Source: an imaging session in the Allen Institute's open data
# A motor cortex neuron that prefers rest comes to earn water without its neighbours

In this session a mouse earned water by activating one neuron in its motor cortex. Unlike most cells around it, the neuron was more active during the rest period beforehand than in the task.

Over 17.5 minutes of training the cell became somewhat more active, but the larger change was in the company it kept. At first it fired when the surrounding cells fired. By the end it fired without them, often as some fell quiet. Its correlation with their average activity slid from +0.54 to −0.17, while the correlations among the other cells barely moved. One reading is that the mouse gave up driving the neuron with a broad, movement-like surge and came to rely on the lulls in which it fires naturally. The change in coupling is measured; that explanation is a guess.

## The circuit and the experiment

Layer 2/3 of primary motor cortex is a network of excitatory cells and inhibitory interneurons that feeds the output neurons of layer 5. A brain-computer interface gives one of its cells a consequence chosen by the experimenter, so that learning can be watched in the very neuron that matters. In published work on this task, mice raise the activity of that "conditioned neuron" within tens of trials, while most surrounding cells change little (Daie and colleagues, 2026, preprint). That work picks cells that are active but respond weakly to the start of a trial, so this one is probably not typical.

Here an eight-month-old female mouse sat head-fixed in a tube. Thirty hand-picked cells, 120 µm deep in upper layer 2/3, were followed by two-photon calcium imaging at 58 frames per second. The mouse was bred to express a calcium indicator and the light-gated channel ChRmine in glutamatergic cells of the Vglut2 lineage. She had also received a virus carrying the indicator jGCaMP8s under a general neuronal promoter, so the sample may include interneurons. Activity is given as ΔF/F, the fractional rise of fluorescence above a cell's baseline. "Neighbours" means the other 29 recorded cells, whose distances from the conditioned neuron are unknown.

Nearly four minutes of rest were recorded, and five minutes later came 122 trials. Each began with the withdrawal of a water spout and a sound cue. Whenever the conditioned neuron's fluorescence exceeded a threshold, the spout stepped closer, and faster for brighter signals. If it travelled 6 mm within 10 seconds, a lick released water. The neuron then had to stay below threshold for 0.2 seconds before the next trial could follow, two seconds later. The mouse succeeded on 111 trials, including the first eleven.

## 1. The conditioned neuron was most active at rest

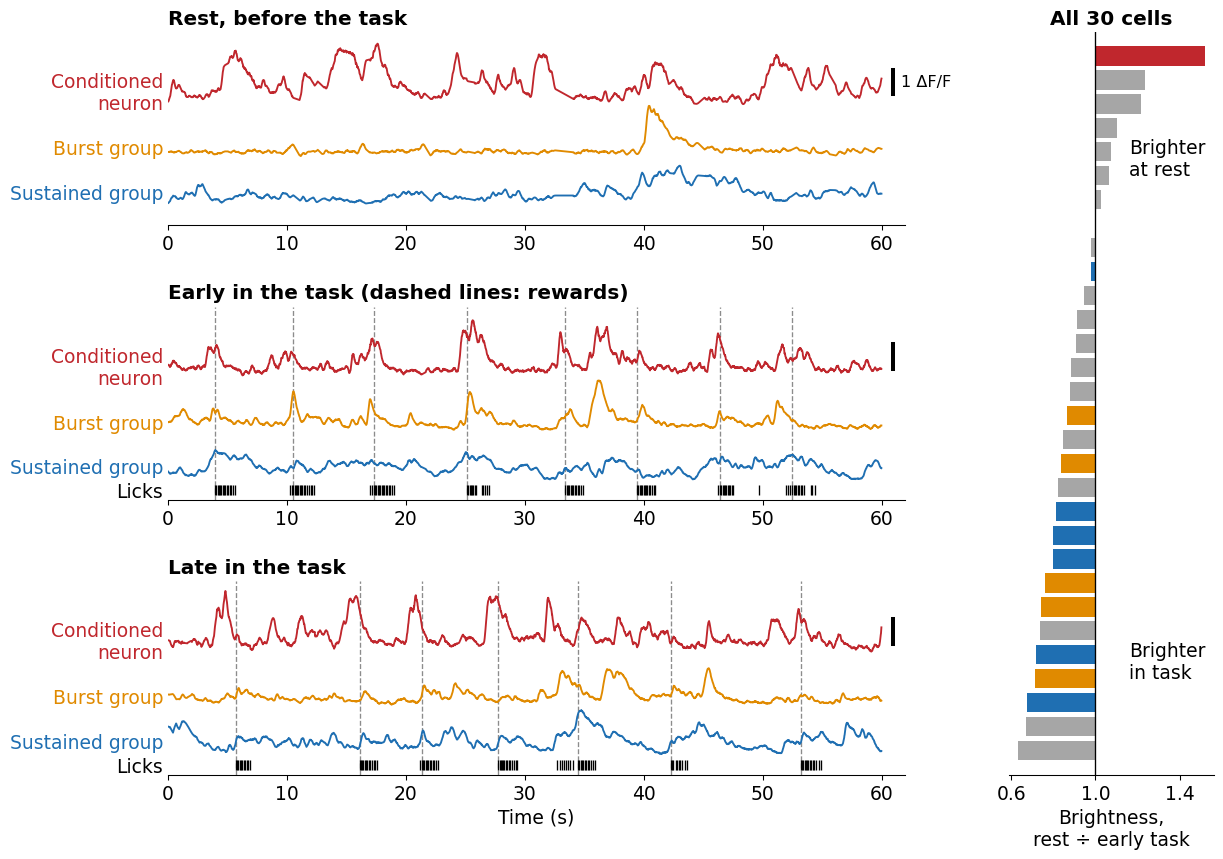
The traces show one minute each of rest, early training and late training, for the conditioned neuron and two groups of neighbours described below. The bars compare each cell's brightness at rest and in the first quarter of the task.

The task woke most of the sampled cells. Of the 29 neighbours, 22 were brighter early in the task than at rest, and the median neighbour rose from 0.20 ΔF/F at rest to 0.36 in the task. The conditioned neuron went the other way, from 0.62 to 0.39. It spent 51% of the rest period above 0.5 ΔF/F, in large waves lasting seconds, against 29% of the task.

Fading of the indicator cannot account for this. The conditioned neuron was 52% brighter at rest than early in the task, the largest excess of any cell, whereas three nearly silent cells were only 2–7% brighter. Two other neurons shared its preference. They were 22–23% brighter at rest, when they rose and fell with it (correlations of 0.46 and 0.56).

At the difficulty used for trials 76–118, its resting activity would have brought the spout in after a median of 1.3 seconds, or 2.4 seconds allowing for 20% fading. The mouse actually took 4.8 seconds, counting misses. But the threshold was set so low that the resting cell exceeded it about 90% of the time, which would have stalled the following trials. Under the full rules it would have earned about 3.6 rewards a minute, or 6.5 with that fading, against the mouse's 5.8. The task thus paid for pauses as well as firing. The cell delayed the next trial by 2–10 seconds after each of the first four rewards, and hardly at all after most later ones.

Its lower activity could reflect that rule or simply a change of state. In layer 5B, movement suppresses some neurons by damping the voltage fluctuations that drive their spikes, while exciting others (Schiemann and colleagues, 2015). A similar loss of slow fluctuations, or added inhibition in the alert animal, could restrain this superficial cell.

## 2. Its neighbours include two nearly independent ensembles

Eleven neighbours fell into two groups according to how their activity covaried. Five cells formed a **burst group**, which was usually near baseline and then fired large, brief events together. Their average pairwise correlation was 0.64. The group exceeded 0.6 ΔF/F for 16% of task time but under 2% of the rest period. It did so within a second of 87% of rewards, twice the chance rate, though this fell from 97% in the first quarter to 64% in the last.

Six cells formed a **sustained group**, with a pairwise correlation of 0.68. These cells fluctuated continuously, rose near reward and stayed up for about three seconds, twice as long as the bout of licking. That plateau developed during the session, from 0.04 ΔF/F in the first quarter to 0.26 in the last. They also covaried during quiet rest (0.41). Pairs drawn across the two groups correlated at only 0.13, so a single shared background signal cannot explain both.

Neither group needed the task. In one episode during rest, the burst group fired strongly and the sustained group stayed high for about ten seconds, while the brain shifted in depth. That looks like a spontaneous body movement. The conditioned neuron joined the start of this episode and then went quiet.

The burst cells may share an input tied to a brisk movement, since they tracked the brain's sideways shifts (correlation 0.47). The sustained cells seem to follow a longer-lasting state, such as posture or arousal. Their smooth, shared activity would suit interneurons that pool local excitation, but no marker identifies them. They also tracked the brain's displacement in depth (0.60, against −0.08 for the conditioned neuron), so part of their signal could be a change of focus.

## 3. The neuron fired more often as the task got harder

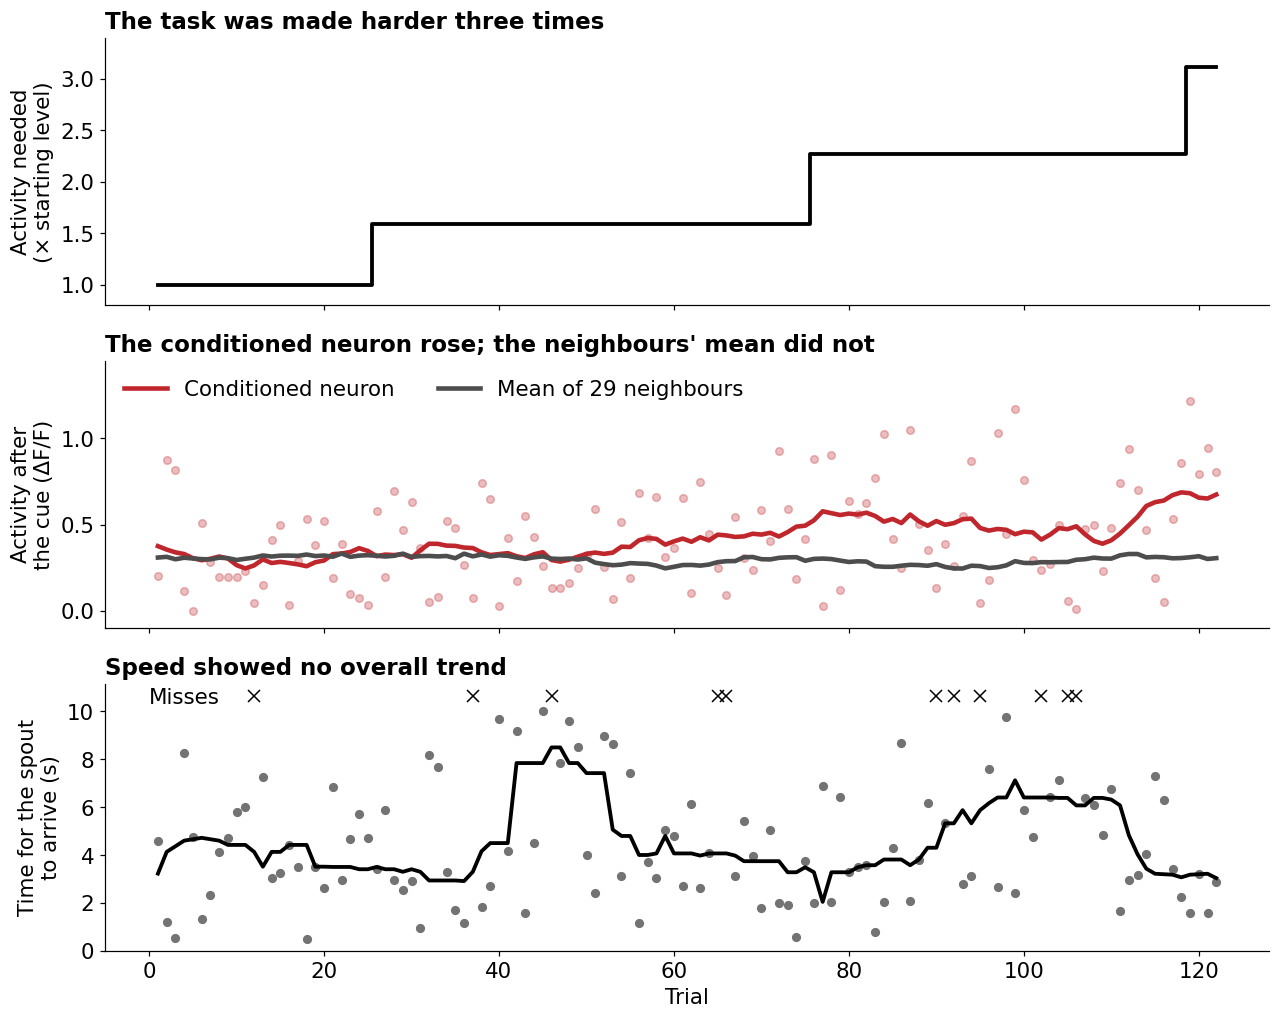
The experimenter slowed the spout three times. From about trials 26, 76 and 119, a reward required 1.6, 2.3 and 3.1 times the original amount of above-threshold activity. Dots are single trials; lines summarise 15 at a time.

The mouse roughly kept pace. She succeeded on 24 of 25, 46 of 50, 37 of 43 and 4 of 4 trials at the four settings. The spout's travel time showed two slow spells but no overall trend, with a median of 3.7 seconds on successful trials.

The conditioned neuron's activity 0.5–3.5 seconds after the cue, on all trials whether rewarded or not, rose from 0.33 ΔF/F in the first quarter of the session to 0.54 in the last (p = 0.015 against shuffled ten-trial blocks). This was the largest increase among the 30 cells, though not by far: individual neighbours rose by up to 0.15 or fell by up to 0.19, leaving their average at about 0.30. Its large events arising from quiet became more frequent, from 6.3 to 9.8 per minute, with little change in size (rises of 0.71 and 0.75 ΔF/F). Counting every large peak, the rate grew by about a third.

The gain was modest. Averaged over whole trials, the cell went from 0.34 to 0.44 ΔF/F and never regained its resting level. These gains allow for a baseline that faded by 9%. The raw brightness that moved the spout stayed flat overall, and its 8% rise after the cue was within chance. The direction agrees with the published results. More events of the same size could mean that a favourable input arrived more often, or that the cell became easier to trigger.

## 4. The neuron lost its coupling to the population

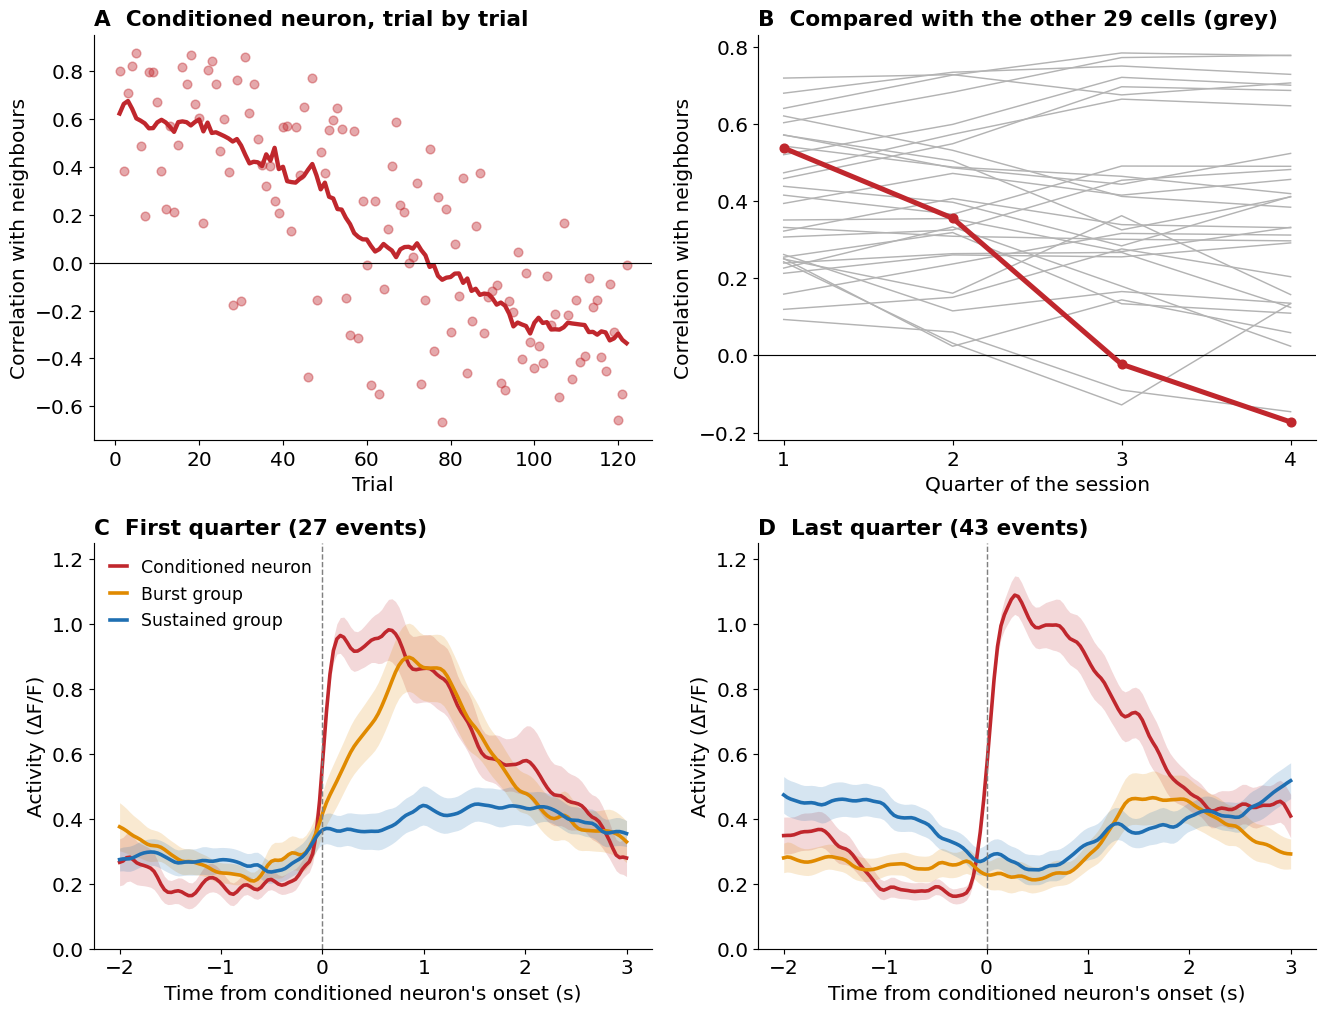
Across the four quarters of the session, the conditioned neuron's correlation with the average of its neighbours was +0.54, +0.36, −0.02 and −0.17 (final 95% interval, −0.27 to −0.08). The decline was gradual, crossing zero after about 75 trials (panel A), and it involved 28 of the 29 neighbours.

No other cell came near this change of −0.71 (panel B). The median neighbour's coupling changed by −0.02, and none changed by more than 0.24 in either direction. Among the neighbours, the mean pairwise correlation was 0.18 early and 0.16 late, and the same pairs stayed strong or weak (the early and late patterns correlated at 0.83).

Early on, when the conditioned neuron began a large event, the burst group rose with it, by 0.33 ΔF/F within half a second (panel C). In the last quarter the burst group did not rise at that moment (−0.03), and the sustained group fell by 0.16 (panel D). The burst group's rise a second later came almost entirely from events that brought water.

The neighbours had withdrawn from the period in which reward was being earned. In the second before water, their mean activity dropped from 0.44 to 0.26 ΔF/F between the first and last quarters. In the second after water it held steady, at 0.49 and 0.47, so they had not simply faded.

One dull explanation is that a slower spout merely pushes licking further away from the neuron's firing. That probably contributes, since about 80% of its large events led promptly to water early on, and only half did late. But the coupling also fell outside licking periods, from +0.28 to −0.31. It fell from +0.35 to −0.21 once the average cue and reward responses were discounted. It even fell while difficulty was fixed, from a single-trial average of 0.38 in trials 26–50 to 0.13 in trials 51–75. Discounting background fluorescence changed little. Discounting brain motion left a fall from +0.56 to −0.08, so the loss of coupling is more secure than the final negative sign.

A simple guess is that this neuron has two sources of drive. One is shared with the burst group and dominated early. The other is effective when the local network is quiet and dominated late. Shifting between them could move one cell's correlations a long way without rewiring its neighbours.

## 5. Late in training, the neuron again fired in lulls, as it had at rest

At rest the conditioned neuron was already nearly independent of the population average (−0.09) and opposed to the sustained group (−0.30). Its correlation with that group became +0.17 early in the task and returned to −0.23 by the last quarter. Its whole profile of partners, meaning which neighbours it fired with and against, also moved back. The profile's similarity to the resting one rose through the quarters from 0.12 to 0.14, 0.49 and 0.68. The median neighbour drifted the same way, but less (0.50 to 0.67).

The lull tended to come first. The opposition was strongest when the sustained group's dip preceded the conditioned neuron's rise, by about 0.5 seconds late in the task and, less distinctly, 0.4 seconds at rest. This would fit release from inhibition, though a common change of state could produce it too, and calcium signals are too slow to establish who drives whom. In rat motor cortex, manipulating inhibition does alter how strongly neurons couple to the population (Kells and colleagues, 2019).

The mouse's movements probably changed as well. The sideways shift of the brain at each reward shrank from about 2.8 to 1.1 µm, but its shift in depth grew from 0.3 to 1.0 µm, so she may have moved differently rather than less.

The case for learning to relax is weak. The neuron's two resting partners did not rejoin it: their late correlations with it were only 0.12 and 0.09. In the second half of the session, a quiet sustained group in the half second after the cue went with somewhat faster trials (rank correlation 0.31, 61 trials), but quiet over two seconds predicted nothing among the 47 longer trials (0.01). Nothing shows that the mouse produced the lulls on purpose. Waning thirst or tiredness could have uncovered the resting pattern without any learning, though her licking collapsed only on the last two trials.

## 6. Most cells rise in rough order around reward, and a few are suppressed

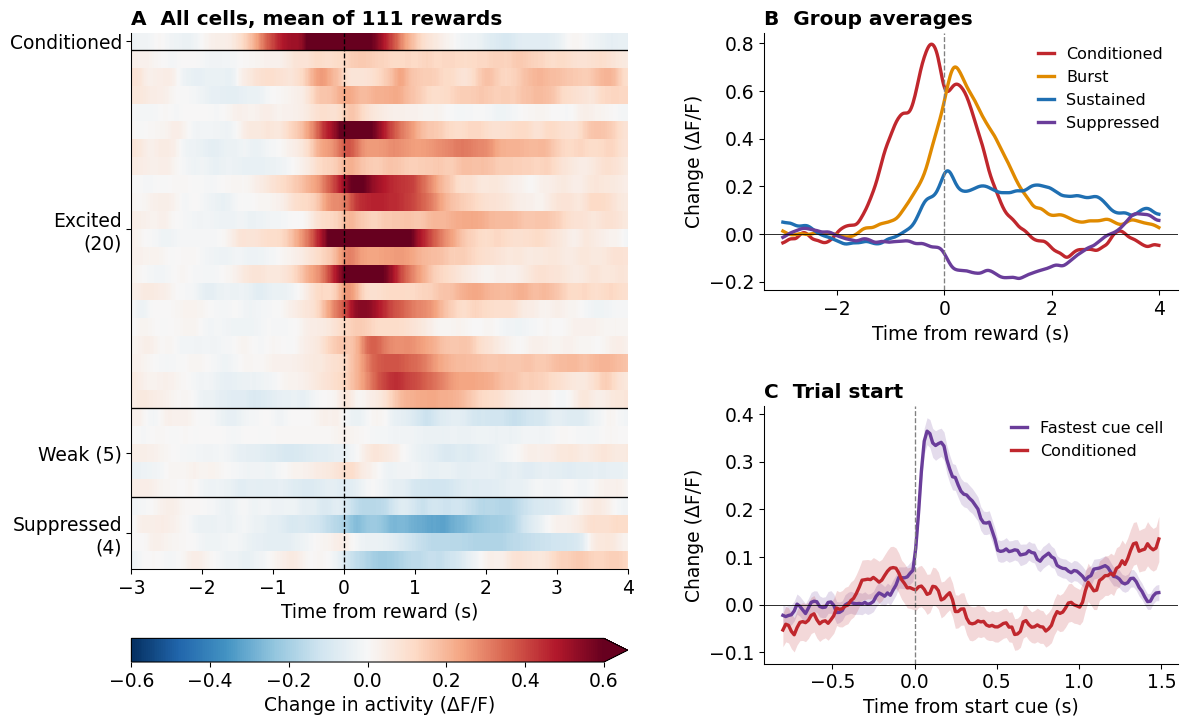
In the second after reward, 21 of the 30 cells were significantly above their level of two seconds or so before it, and four were below. The weakest rises may be background light, since one belonged to a nearly silent cell. The conditioned neuron led, reaching half its peak 1.0 second before water and peaking 0.2 seconds before. That lead is built into the task, since its activity causes the reward.

The other 20 excited cells reached half their peaks between 0.65 seconds before and 0.64 seconds after water, with a median of 0.24 seconds before. That median lead shrank from 0.44 seconds in the first quarter to 0.03 in the last. The order was moderately repeatable between random halves of the trials (rank correlation 0.65). Sixteen were half active before water arrived, so the water itself cannot have started their response. The first lick came a median of 0.12 seconds before water, and the approaching spout or preparation to lick is the likelier trigger.

The four suppressed cells dropped by 0.13–0.29 ΔF/F and, as a group, stayed low for about two seconds. Nearly silent cells dipped by at most 0.05, and the suppression persisted on the third of trials with the least brain motion. Inhibition recruited during drinking, or withdrawal of an input active during waiting, could explain it.

The start of a trial clearly excited only five cells, and three of these were among the four that reward suppressed. The sharpest responder peaked about 0.1 seconds after the cue, at 0.37 ΔF/F, and rose on 88% of trials (panel C). It also responded on all 11 trials that followed a miss, so its response was no mere rebound from drinking. This suggests a fast sensory input, from the sound or the withdrawing spout. The conditioned neuron had no such response, perhaps one reason it was chosen, and began to climb only after about a second.

## 7. Light-driven bursts barely spread to the other cells sampled

About twenty minutes after the task, 18 other cells were recorded while a laser delivered 1,535 stimulations, each aimed at a group of four targets. The exact times and targets were not available, so responses are recognised only by their rhythm. Of 888 sharp calcium events, 88% fell on a beat of 1.12 seconds, where about 21% would be expected by chance. Nine cells each gave more than 50 such events. These peaked at 0.7–1.6 ΔF/F and decayed by half in 0.2–0.3 seconds.

When one of these nine fired, the other recorded cells hardly changed. Across 153 directed pairings the median effect was −0.003 ΔF/F, and 95% lay within about 0.03 of zero. One pair of cells rose together by about 0.18, which shared targeting or stray light could explain as well as a synapse.

A brief burst in one or a few cells thus recruited almost nothing in this small sample. If the same holds for the cells recorded in the task, their tight ensembles probably need shared input or many cells acting together. Weak connections and inhibition would largely escape notice in such quiet cells.

## What this session adds

In this mouse, a neuron's coupling to its surroundings changed from strongly positive to slightly negative within minutes. Its firing level alone would have hidden most of that change. Its neighbours kept their correlations with one another but came to fire later, closer to the water. The end point resembled a pattern the circuit already had at rest, so part of what looks like learning to single out a neuron may be a return to the state in which that neuron already fires apart from most others.

This rests on one conditioned cell, a small selected sample and no direct measure of body movement or arousal. If the idea is right, mice given a rest-preferring neuron should grow stiller before reward as they improve, and the same uncoupling should be weaker when water is delivered regardless of what the neuron does.

